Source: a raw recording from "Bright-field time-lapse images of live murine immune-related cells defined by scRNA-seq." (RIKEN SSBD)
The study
The depositors filmed single live mouse cells in bright field, then isolated each with an automated cell picker and profiled it by single-cell RNA sequencing, which gave its type. One set covers three cell lines (T cell, leukemia, hematopoietic progenitor), the other primary blood mononuclear cells.

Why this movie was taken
It is one of many recordings in a collection pairing a cell's live images with its sequencing-defined type, and was not chosen for any event. It shows one cell typed as the T cell line; the three lines were apparently imaged as a mixture (inferred from the file name). Greyscale transmitted light, one focal plane, inverted microscope, 20x objective; no fluorescent marker, and brightness is optical contrast that depends on focus. 30 frames, 1 min apart, 0 to 29 min. Field 32 x 32 µm, enlarged 4x (bicubic) to 0.08 µm per pixel, so fine detail is limited by the original 0.32 µm pixels. Contrast is fixed; no frames were dropped or averaged. The crop appears re-centred on the cell, so travel cannot be read. No treatment is recorded; medium, temperature and substrate are unknown.

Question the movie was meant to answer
What do the outline, size and internal texture of a live cell of this type look like over half an hour, and do they change?

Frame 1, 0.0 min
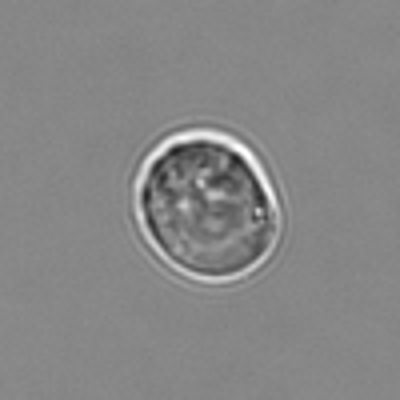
The system is a single mouse T-line cell, a lymphoid cell that grows in suspension and has a large nucleus surrounded by a fairly thin cytoplasm with mitochondria, vesicles and lipid droplets. In T cells generally, an actomyosin cortex under the membrane holds the cell round by balancing tension against internal pressure. Local weakening of the cortex, or actin polymerization, lets the surface bulge, ruffle or polarize within minutes. Half an hour at one-minute intervals can therefore test whether this cell's cortex and organelles are quiet or active; it covers only a small part of a cell cycle.

The cell now appears intact and slightly oval, about 12.7 by 11 µm, which is larger than a typical resting lymphocyte and fits a growing cell line. Its continuous, sharp refractile edge suggests an unbroken membrane, and no blebs, pseudopods or cleavage furrow are visible. One flank is flattened and meets a rounder shoulder, so cortical tension or weak contact with the substrate may differ there. A small, highly refractile granule lies just inside that shoulder, probably a lipid droplet or vesicle. The coarse mottling elsewhere probably mixes organelles with chromatin and nucleoli; a smoother, rounded central region may be part of the nucleus, but no nuclear boundary can be traced without a label.

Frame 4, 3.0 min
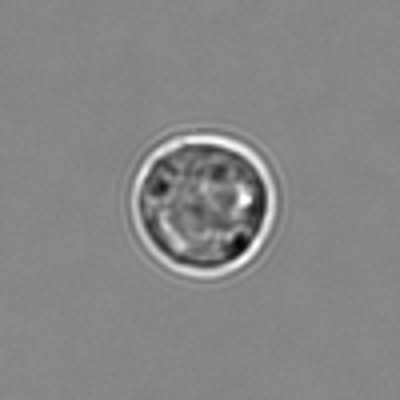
The cell loses its polarity and becomes almost spherical, mostly in the last minute. It stays slightly elongated through 1 and 2 min, about 11.4 by 12.8 µm, with the original flat flank already gone. By 3 min it is about 11.4 µm in every direction, so its outline shrinks along the long axis without widening. Probably the cortex contracted and the cell became taller at constant volume. A loosely attached ovoid cell tipping toward end-on would look much the same, and true water loss cannot be excluded from one plane.

Some rolling seems likely, because the long axis and shoulder first turn in the same direction around the cell. A dark body appears beneath the shoulder at 1 min and persists; it may be the earlier granule at another focus, or a vesicle or vacuole. Other dark bodies, a strongly refractile patch and a curved band are now clearer, which could mean organelles moving or rotating into focus. The unbroken edge, without blebs, gives no sign of rupture.

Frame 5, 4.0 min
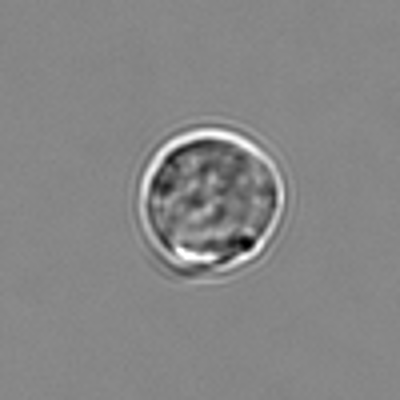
The cell breaks its brief symmetry within a minute, and the change is local. One flank flattens into a shoulder. About a third of the way around the cell, next to the persistent dark body, the previously smooth edge becomes kinked and doubled: a bright refractile strip lies just inside the outline, a dark line crosses the rim, and a faint contour lies beyond. The overall width stays near 11.5 µm, so nothing suggests swelling or shrinkage.

The likeliest cause is a change in the actomyosin cortex that folds the membrane or starts a shallow ruffle or bleb, partly above or below the focal plane. A small indentation would look similar, and one plane cannot separate them. The rest of the edge is continuous, so rupture seems unlikely.

Two dark bodies keep nearly the same positions relative to the cell centre, which argues against much rolling this minute. The earlier refractile patch and curved band are gone, probably because those organelles moved or left focus. The rounding at 3 min was therefore transient.

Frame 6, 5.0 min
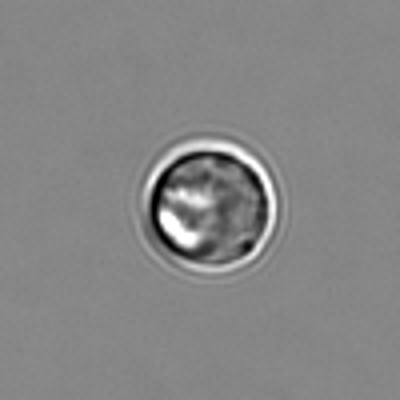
The cell shows a smaller, nearly circular outline within a minute, but its active flank has probably moved out of the focal plane rather than been smoothed away. Its outline narrows from about 11.5 to 10.6–11 µm, and the kink and doubled edge are gone without rupture. If the cell was near-spherical at 3 min, constant volume would now need a height of about 13 µm, so it is probably elongated along the viewing axis. Water loss is possible, and a focus shift could explain part of the narrowing, since the dark band inside the rim has also thickened.

The refractile strip is replaced by a broad patch farther inside the cell and about a tenth of a turn around it, with a second bright band nearby. Beside that patch the refractile rim is almost lost over about a sixth of the outline, as expected where the surface curves above or below focus. The patch may therefore be the fold or a new pole lying over or under the body, although cortical contraction drawing in slack membrane, or a lipid-rich region coming into focus, could look similar. The dark body beside the old kink barely moves, which argues against the whole cell simply spinning in plane. A faint flattening persists on the earlier flattened flank.

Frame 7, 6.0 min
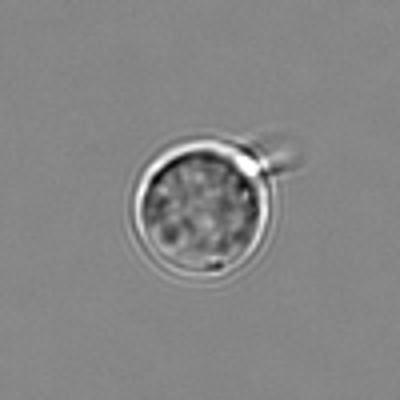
The cell now carries a thin surface projection on one side, while its body stays round and about 10.7 µm wide, almost unchanged from 5 min. A small, strongly refractile wedge sits at the rim, and from it a faint process spreads outward for about 3 µm. Probably this is an actin-supported fold, veil or short uropod-like tail, partly out of focus; an attached fragment or a neighbour's debris would look similar. A large pressure-driven bleb would usually be rounder and smoother.

The broad patch across the opposite side of the cell has vanished, leaving a finely mottled interior. One economical explanation is that the cell rolled and carried an existing projection from its face to its edge, as a fold lying over or under the body at 5 min would allow. The rim-side dark body, if it is the same one, has shifted about 30° around the cell, which fits some turning, and the remaining interior texture is almost completely replaced. New outgrowth within the minute remains possible. The rest of the rim is continuous, with no sign of lysis.

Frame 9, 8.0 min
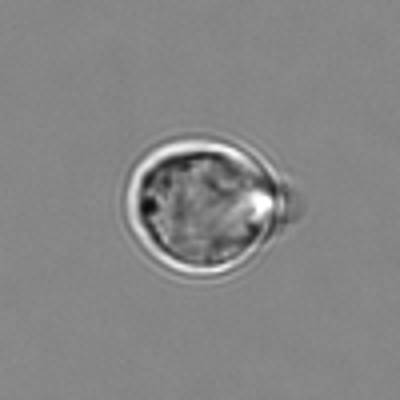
The T cell shows a rounded surface lobe at 7 min, and by 8 min its body is drawn out toward that same site. At 7 min the thin process seen earlier is replaced by a smooth lobe about 4–5 µm wide, bulging nearly 3 µm past a still-round body. That shape makes a bleb more plausible than it seemed at 6 min: cytoplasm pushed out where the cortex is weak or loosely attached. An out-of-focus lobe, tilting into view, could also explain the earlier thin appearance.

By 8 min the body tapers to a blunt pole, about 12.2 by 10.7 µm, with a refractile wedge and only a faint cap beyond. The lobe has probably been partly drawn in or has tipped out of focus. A short uropod-like pole or an attached fragment remains possible.

Between 7 and 8 min, lobe and a dark body on the opposite side both shift about 30° in the same direction, supporting whole-cell turning. The continuous rim shows no sign of lysis.

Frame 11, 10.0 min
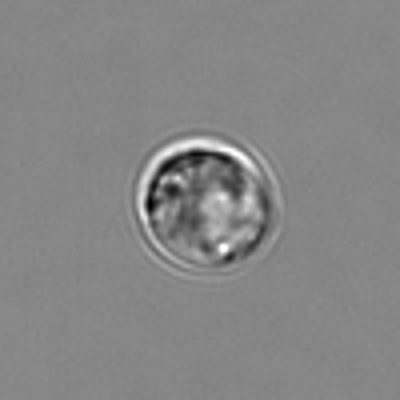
The T cell loses its visible lobe by 9 min and rounds up by 10 min, so the protrusion is taken in or carried out of view before the body loses its taper. At 9 min the faint cap is gone, but the cell is still about 11.8 by 10.7 µm. Its pole is broad and blunt, one flank beside it is flattened, and the refractile wedge has given way to two bright bands beneath the pole. By 10 min the cell is about 10.6 µm in both directions.

One reading is bleb retraction: in other cells a cortex reforms under a bleb and draws it back over 1–2 min (PMC4632591), and the bands could be folded membrane. The lobe may instead have tilted above or below the body. The dark body opposite the pole stays about 1.5 µm inside the edge and barely moves around the cell. That argues against in-plane spinning and against a full end-on tip, which would carry it inward; a partial tilt remains possible. The bands give way to diffuse brightness and a small refractile granule near the rim, perhaps a droplet or vesicle. The edge stays continuous, though weaker on the former lobe side, with no sign of lysis.

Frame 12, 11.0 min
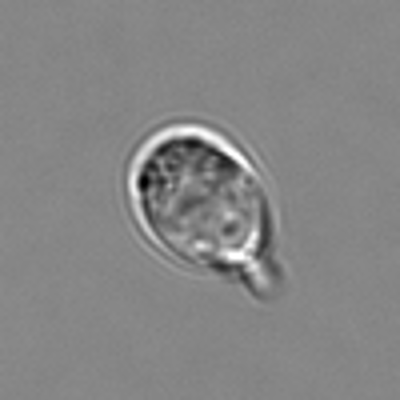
The T cell now shows clear polarity: a rounded body about 13 by 10 µm tapers to a neck, from which a stubby process about 3–4 µm long and 2–3 µm wide extends. This narrow stalk looks more like a uropod, the ERM-rich rear of polarized T cells (PMC2808253), than a round bleb. Without visible travel, however, front and rear cannot be assigned.

The process lies toward the side where the lobe disappeared, so the cell has probably kept one polar axis through its round state. A partial tilt may have hidden part of the neck at 10 min, and the refractile granule then may have belonged to it. A full end-on tip is unlikely: a dark body on the far side stays close to the rim at 9, 10 and 11 min, if it is the same one, whereas tipping would carry it inward. Rapid extension from the same pole within the minute therefore probably contributed.

Strongly refractile bands mark the neck, probably folded or sharply curved membrane. A ringed dark body beside it could be a vesicle or vacuole. The rest of the rim remains continuous, giving no sign of lysis.

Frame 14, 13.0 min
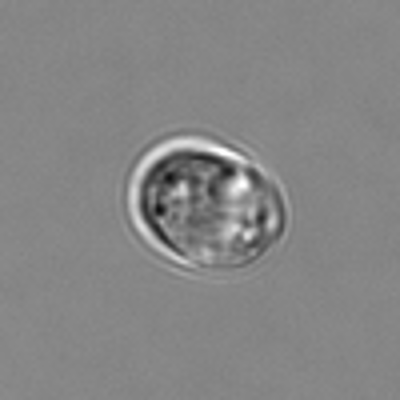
The T cell takes in or hides its narrow process within a minute, then shortens along the same general axis. By 12 min the stalk and neck are gone, and the cell is a blunt capsule about 14 by 10 µm with only a slight waist on one flank. By 13 min it is a smooth egg, about 12.5 by 10.5 µm, with its long axis turned roughly 35°, about twice as far as the texture beneath the rim.

The pole changes from tapered to broad, so a fixed shape simply tipping or turning is not enough. Probably the cortex relaxed at the neck and cytoplasm filled the pole, then contraction rounded it, though a stalk folded out of view is possible.

The strong crescent inside the pole at 12 min shows contrast opposite to the other end, so that pole probably sat at another height. It then breaks into separate refractile patches, perhaps folded membrane or vesicles. A faint line across the body at 12 min does not persist, and no paired furrow supports division. The outline stays closed.

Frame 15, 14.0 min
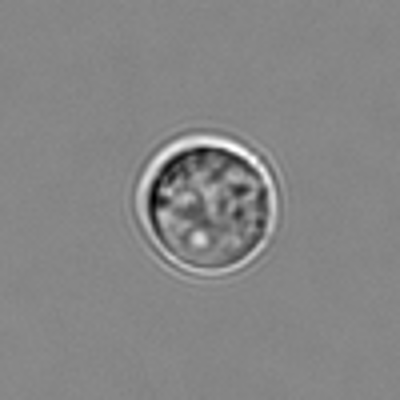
The T cell loses its elongation within this minute and becomes a near-sphere about 11 µm across. An egg 12.5 by 10.5 µm, if symmetric about its long axis, has the volume of a sphere about 11.1 µm wide. Cortical contraction at constant volume would therefore fit without any water loss. An egg tipped fully end-on would look about 10.5 µm wide, which slightly favours true rounding, but the difference is only about two original pixels.

The former blunt pole, which lacked a bright edge at 13 min, has regained a refractile rim, so the surface is more even in height or curvature. That rim is still only about half as strong as on the far side, so some difference in height may remain. The pole's patches are replaced by one round refractile spot about 1.4 µm wide, well inside the outline: a droplet or vesicle, or a remnant of the pole seen end-on. The dark bodies are also rearranged, so some rolling probably accompanied rounding. As at 3 and 10 min, the round state follows a polarized one, and the closed rim shows no lysis.

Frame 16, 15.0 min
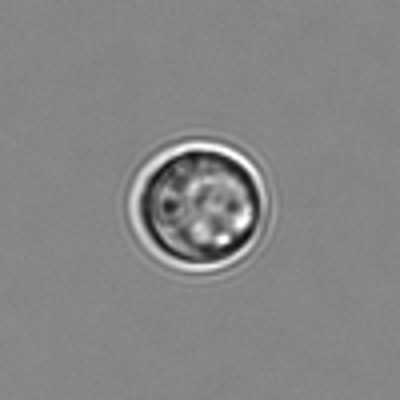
The T cell stays rounded but becomes slightly more compact, and its interior is rearranged within the minute. Its outline narrows from about 11.2 µm to roughly 10.9 by 10.4 µm, while the dark band inside the rim thickens. If the 14 min shape was a true sphere, constant volume would make the cell about 12 µm tall now. It may therefore be elongating or tipping along the viewing axis, although a focus shift could explain much of this small narrowing.

The single refractile spot gives way to two intense spots just inside one flank and a broader patch deeper in. A curved refractile band, about 4–5 µm across, partly encloses a mottled area nearby. These could be the folded membrane of a pole or lobe lying above or below the body, which would weaken the full rounding I favoured at 14 min; clustered vesicles, droplets or a nuclear contour are alternatives. A distinct, ringed dark body on the opposite flank fits organelles rolling or moving into focus. The closed rim shows neither lysis nor a cleavage furrow.

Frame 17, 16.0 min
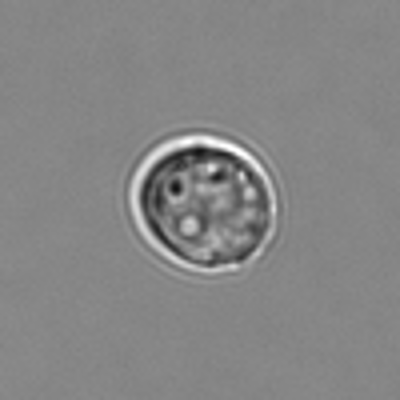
The T cell elongates again, along an oblique axis and toward the flank where the two intense refractile spots lay at 15 min. It goes from nearly round to a blunt egg of about 12 by 10.7 µm, with two flattened sides and a slightly uneven pole. The spots and the curved band vanish as this pole appears, so they were probably folded or out-of-focus membrane of the pole rather than fixed droplets. The rim is weak there, as at 13 min, which suggests a pole that is thinner or at another height.

Cytoplasm pushing into a softer patch of cortex, or a tilted cell rolling back side-on, could each produce this; nothing here requires swelling. The ringed dark body turns about 30° around the cell, while another dark body appears away from any clear predecessor, so simple in-plane spinning does not explain the new arrangement. A round refractile body about 1.5 µm wide is probably a vesicle or droplet, perhaps the 14 min spot. The outline stays closed.

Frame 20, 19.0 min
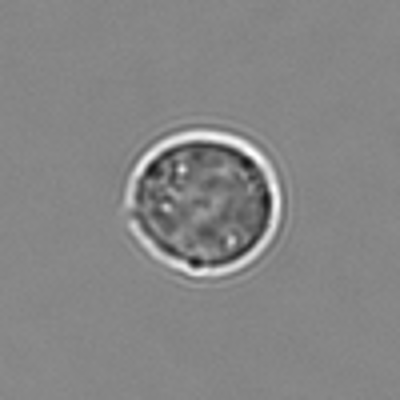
The T cell rounds again by 18 min, as its weak-rimmed pole fills out into the general contour. At 17 min it is still an egg, about 12.4 by 11 µm, with a doubled edge along one flank of that pole. By 18 min it is nearly circular, about 11.7 µm across, with a refractile rim where the pole was. A symmetric 17 min egg would make a sphere about 11.5 µm wide, so cortical contraction at roughly constant volume remains the simplest explanation, although rolling is likely too. At 19 min it is slightly oval, about 12.5 by 11.7 µm.

What appears to be the same dark body moves about 110° around the cell and outward to the rim, 2–3 µm per minute, reversing its drift between 15 and 16 min. The texture near the rim turns by only about 10° or less each minute, so in-plane spinning is insufficient; rolling or cytoskeletal transport could contribute.

A small gap in the rim at 18 min and a narrow notch at 19 min appear on the flank away from the former pole, and at 19 min the edge bulges slightly beside the dark body. The notch is probably a membrane fold or small out-of-focus ruffle; without collapse or loss of interior contrast, rupture is unlikely.

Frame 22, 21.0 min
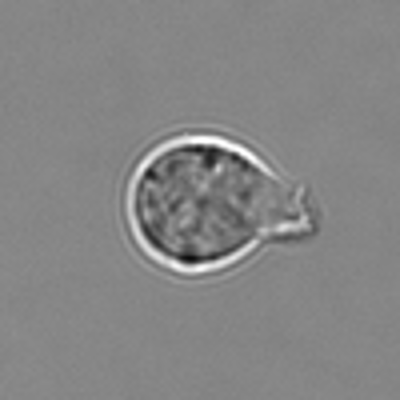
The T cell polarizes again, and this time a process probably extends or unfolds locally rather than simply rolling into view. At 20 min the cell is nearly round and the 19 min notch has closed, which supports a transient fold over rupture. On the opposite side, an intense refractile spot and an oblique line have appeared inside the outline. By 21 min that side tapers into a process about 3–4 µm long and wide, making the cell about 15 by 11 µm.

Two dark bodies, one at the rim beside the pole axis and one on the far flank, keep nearly the same positions. A large roll should have moved at least the far one, if these are the same bodies. The spot and line may therefore have been membrane of the folded process.

The process has a ragged end and strongly refractile folds along one side, more like a uropod or ruffled membrane than a smooth bleb. Actin remodelling with cortical contraction is the likely driver. The body's rim remains sharp, with no sign of lysis.

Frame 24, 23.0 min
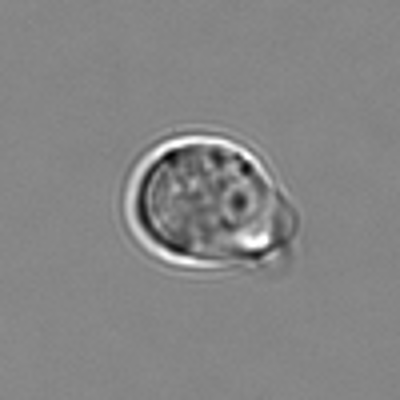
The T cell takes in or folds over its ragged process within a minute, then puts out a smoother lobe from the same pole. By 22 min the cell is about 12 by 11 µm, with a strongly refractile crescent just inside that pole, probably folded membrane of the process. By 23 min it is about 14 by 10.5 µm, and a thin, rounded lobe roughly 4 µm wide extends about 2 µm past the body, with a compact refractile patch at its base.

Several dark bodies along the rim keep roughly similar positions as the pole changes, although one on the opposite flank fades by 23 min. This supports local remodelling over a large roll and suggests a persistent weak or active cortical site. The lobe's smooth edge and lack of visible organelles suggest a bleb, but a thin actin-supported veil would look similar.

A ringed dark body appears near the pole, probably a vesicle or vacuole moving or coming into focus. The body rim stays sharp, without signs of lysis.

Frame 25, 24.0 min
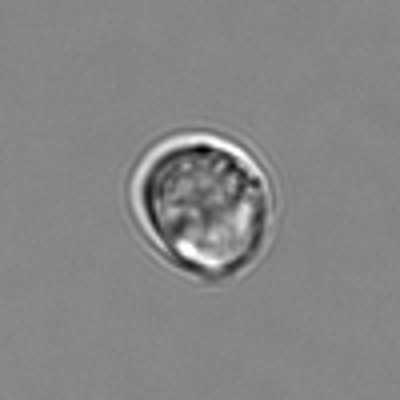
The T cell takes in or hides its smooth lobe within a minute and becomes more compact, about 11.7 by 10.8 µm, but it does not fully round up. A shallow, blunt point remains, roughly 70° around the cell from the lobe, with a strongly refractile crescent beneath it.

The dark bodies at the rim, if they are the same ones, shift in the same direction but only about 20–35°. In-plane turning alone therefore cannot explain the change. Probably the cell rolled while the pole was remodelled, with cortical contraction gathering lobe membrane into the crescent. The weak or active cortical site may also have moved along the surface, so the fixed site suggested at 23 min is less certain.

The ringed dark body is no longer recognizable, which fits a vesicle moving or rolling out of focus. The pole's edge has dark-over-bright contrast opposite to the rest of the rim, so it probably sits at another height. The outline stays closed, with no sign of lysis.

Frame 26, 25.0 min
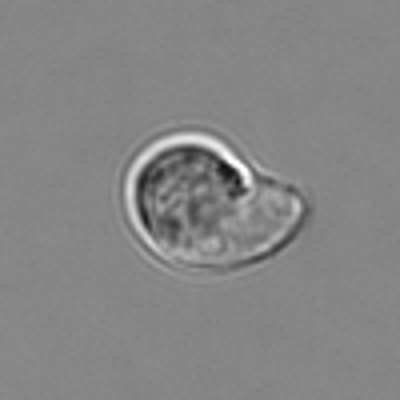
The T cell pushes out its broadest protrusion so far within this minute, lengthening from about 11.7 to nearly 15 µm. The lobe is roughly 6–7 µm wide at its base and extends 4–5 µm past a still-round body. A sharp cleft marks one side of its base, while the other side runs smoothly into the body.

The dark bodies beside the cleft, and another on the far flank, stay close to their 24 min positions. Local outflow therefore fits better than a large roll, although tilting could add to it. The crescent and the flank's refractile patch vanish, so membrane folded there may have unfolded into the lobe.

The pale, finely granular interior and smooth edge suggest cytoplasm driven by cortical contraction through a weakened cortex, as in a large bleb. A broad actin-driven pseudopod remains possible. The lobe's opposite edge contrast suggests it is thinner or at another height, so its larger outline need not mean swelling. The 24 min point, about 80° away, was not the site of outgrowth. The edge remains closed.

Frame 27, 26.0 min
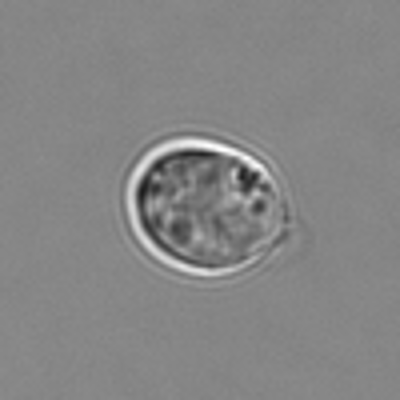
The T cell merges its broad lobe into the body within this minute, becoming an egg of about 13 by 11 µm rather than fully rounding. The cleft disappears, and the tip draws back by about 1.5 µm. The dark bodies that crowded beside the cleft now lie 1–2 µm nearer the pole and are partly separated, so organelles probably entered the lobe's base as the neck widened. This fits cortical relaxation at the neck and renewed contraction at the tip, as when a bleb regains its cortex, although an actin-driven pseudopod could also be absorbed.

The dark body on the far flank stays close to its earlier position, if it is the same one, which argues against a large roll. The flank opposite the cleft regains its refractile rim, so it is probably thicker or back at the body's height. The pole remains weak-edged, with a faint wisp beyond it, perhaps a thin remnant of the lobe. The body keeps its shape and internal contrast, giving no sign of lysis.

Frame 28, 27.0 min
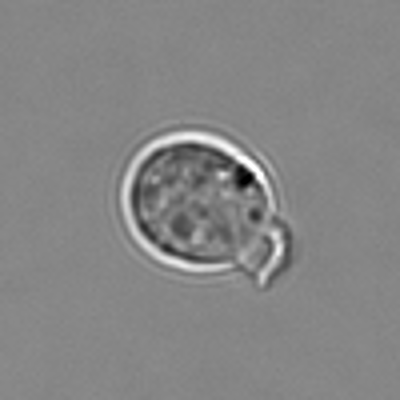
The T cell gathers its broad pole into a narrower, folded process within this minute. The body stays about 12 by 11 µm, while a stubby process with a base about 4–5 µm wide extends 2–3 µm past it, about 25° around the cell from the faint wisp at 26 min. The refractile rim now reaches closer to both sides of this base, so the weak-edged zone has narrowed.

Contraction of the surrounding cortex probably left slack membrane, which collects into the curved, refractile ridge along the process's outer edge. Its angular, hooked end looks more like a ruffle or uropod-like fold than a pressurized bleb. The 26 min wisp may have been the same membrane out of focus, so unfolding and new actin-driven extension both remain possible.

The isolated dark body near the pole and the large one on the far flank barely move, arguing against a large roll. The dark cluster by the rim becomes one compact body, perhaps vesicles or droplets crowding together or overlapping in focus. The body shows no sign of lysis.

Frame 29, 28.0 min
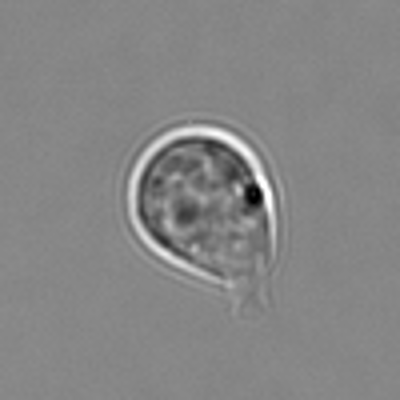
The T cell stretches into a teardrop within this minute, its flanks straightening and converging on a faint process about 3 µm long and wide. The whole cell reaches about 16 µm, about as long as the stalked cell at 11 min. The process and the two main dark bodies shift in the same direction by roughly 15–25°, and the refractile granule keeps its place beside the rim-side dark body. The cell therefore probably turned in plane, carrying its pole along, rather than starting a new one elsewhere.

The taper is new, so turning alone is insufficient. Cortical contraction probably drew the body toward the pole while cytoplasm filled the base of the folded process, which has lost its hooked, refractile ridge. The process now has pale, splayed edges, as expected of unfolded membrane, a thin actin-supported tail or a part lying out of focus. A uropod-like tail, perhaps weakly attached, fits better than a round bleb. The small dark body near the pole is lost, probably to focus. The body's retained contrast gives no sign of lysis.

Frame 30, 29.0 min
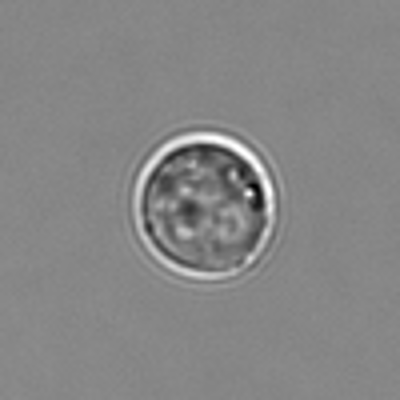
The T cell takes in its tail and rounds up within this final minute, from a teardrop about 16 µm long to nearly circular, about 11.2 by 11.8 µm. The rim-side dark body and the one on the far flank barely move relative to the cell, so true retraction fits better than tipping end-on. Cortical contraction probably pulled the thin process in and spread its cytoplasm through the body; the final size needs no water loss. A small refractile bead and a thinner rim remain near the former pole, probably its last folded membrane. The rim-side dark body becomes a crescent around an intense spot, as expected if clustered vesicles or droplets shifted or changed focus.

Over the half hour, this cell repeatedly switched between round and polarized without lasting swelling, lysis or division. That suggests an active cortex, although actin and myosin were not seen, and some earlier roundings may include rolling.

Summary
This T-line cell behaves as a deformable, fluid-filled body whose shape probably depends on actomyosin cortical tension, internal pressure and surplus surface membrane. Known T-cell biology suggests this mechanism; actin and myosin were not imaged. The cell started slightly oval with one flattened flank (0 min), rounded by 3 min, folded part of its edge at 4 min and showed a compact outline at 5 min, probably with its active flank out of focus. A thin projection, then a lobe, appeared at 6–8 min. It was round at 10 min, bore a narrow uropod-like stalk at 11 min, and shortened through an egg shape to near-round by 14–15 min. A blunt pole at 16–17 min was followed by rounding at 18 min. After this quieter spell came a ragged process (21 min), a smooth lobe (23 min), a broad bleb-like lobe (25 min) and a 16 µm teardrop (28 min), before rounding at 29 min. From 8 to 17 min and again from 21 to 29 min the active pole stayed within about a quarter-turn on one side of the cell, as if one polarity site persisted through the round states. Rolling probably contributed to some earlier changes; stable internal landmarks favour real remodelling in several later ones.

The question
The movie answers the question partly. Outline clearly changes: the cell switches between round (3, 10, 14–15, 18, 20, 29 min) and polarized or lobed (7–8, 11–13, 21, 23, 25, 27–28 min), often within a minute. Projected size varies, with round states about 10.5–12 µm wide and a greatest length of about 16 µm (11 and 28 min), but shows no lasting trend; volume cannot be measured from one plane. Texture is coarsely mottled, with dark bodies and refractile granules that rearrange, as between 15 and 29 min. Rolling, focus and organelle movement cannot be fully separated, and no nuclear boundary is traceable. This cell is not a safe model for its type: three other cells typed as the same line were about 15–40% wider, with knobbier outlines that changed less from minute to minute.

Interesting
1. The cell makes both smooth lobes (7, 23, 25 min) and angular or tail-like processes (11, 21, 27–28 min). It may mix pressure-driven blebs with actin-supported or uropod-like structures; in other T cells, loss of microtubules or partial loss of Arp3 shifts cells toward blebbing (PMC2808253, PMC7028084). Confidence is moderate for the two shapes, low for mechanism. Fast imaging of membrane and F-actin, with separate myosin II and Arp2/3 inhibition, would test this.

2. Refractile crescents, bands or spots precede some protrusions (5 to 6, 15 to 16, 20 to 21, 24 to 25 min) and appear as others are lost from view (9, 12, 22, 24 min). The cell may store surface membrane in folds and reuse it. The patches are also largest when the outline is smallest (such as 5, 9, 13, 15 and 24 min), which equally fits a pole pointing above or below focus. Confidence in stored membrane is therefore low. Three-dimensional membrane imaging would tell.

3. Dark bodies crowd near the rim beside the active side at 24–27 min, and one encloses an intense spot at 29 min. They could be vesicles or droplets gathered near a polarity site; endo-lysosomes gather at the uropod in polarized T cells (PMC13503823), though a chance arrangement is equally possible here. Confidence is low. Lysosome, lipid and centrosome labels, tracked in three dimensions across many cells, would test it.

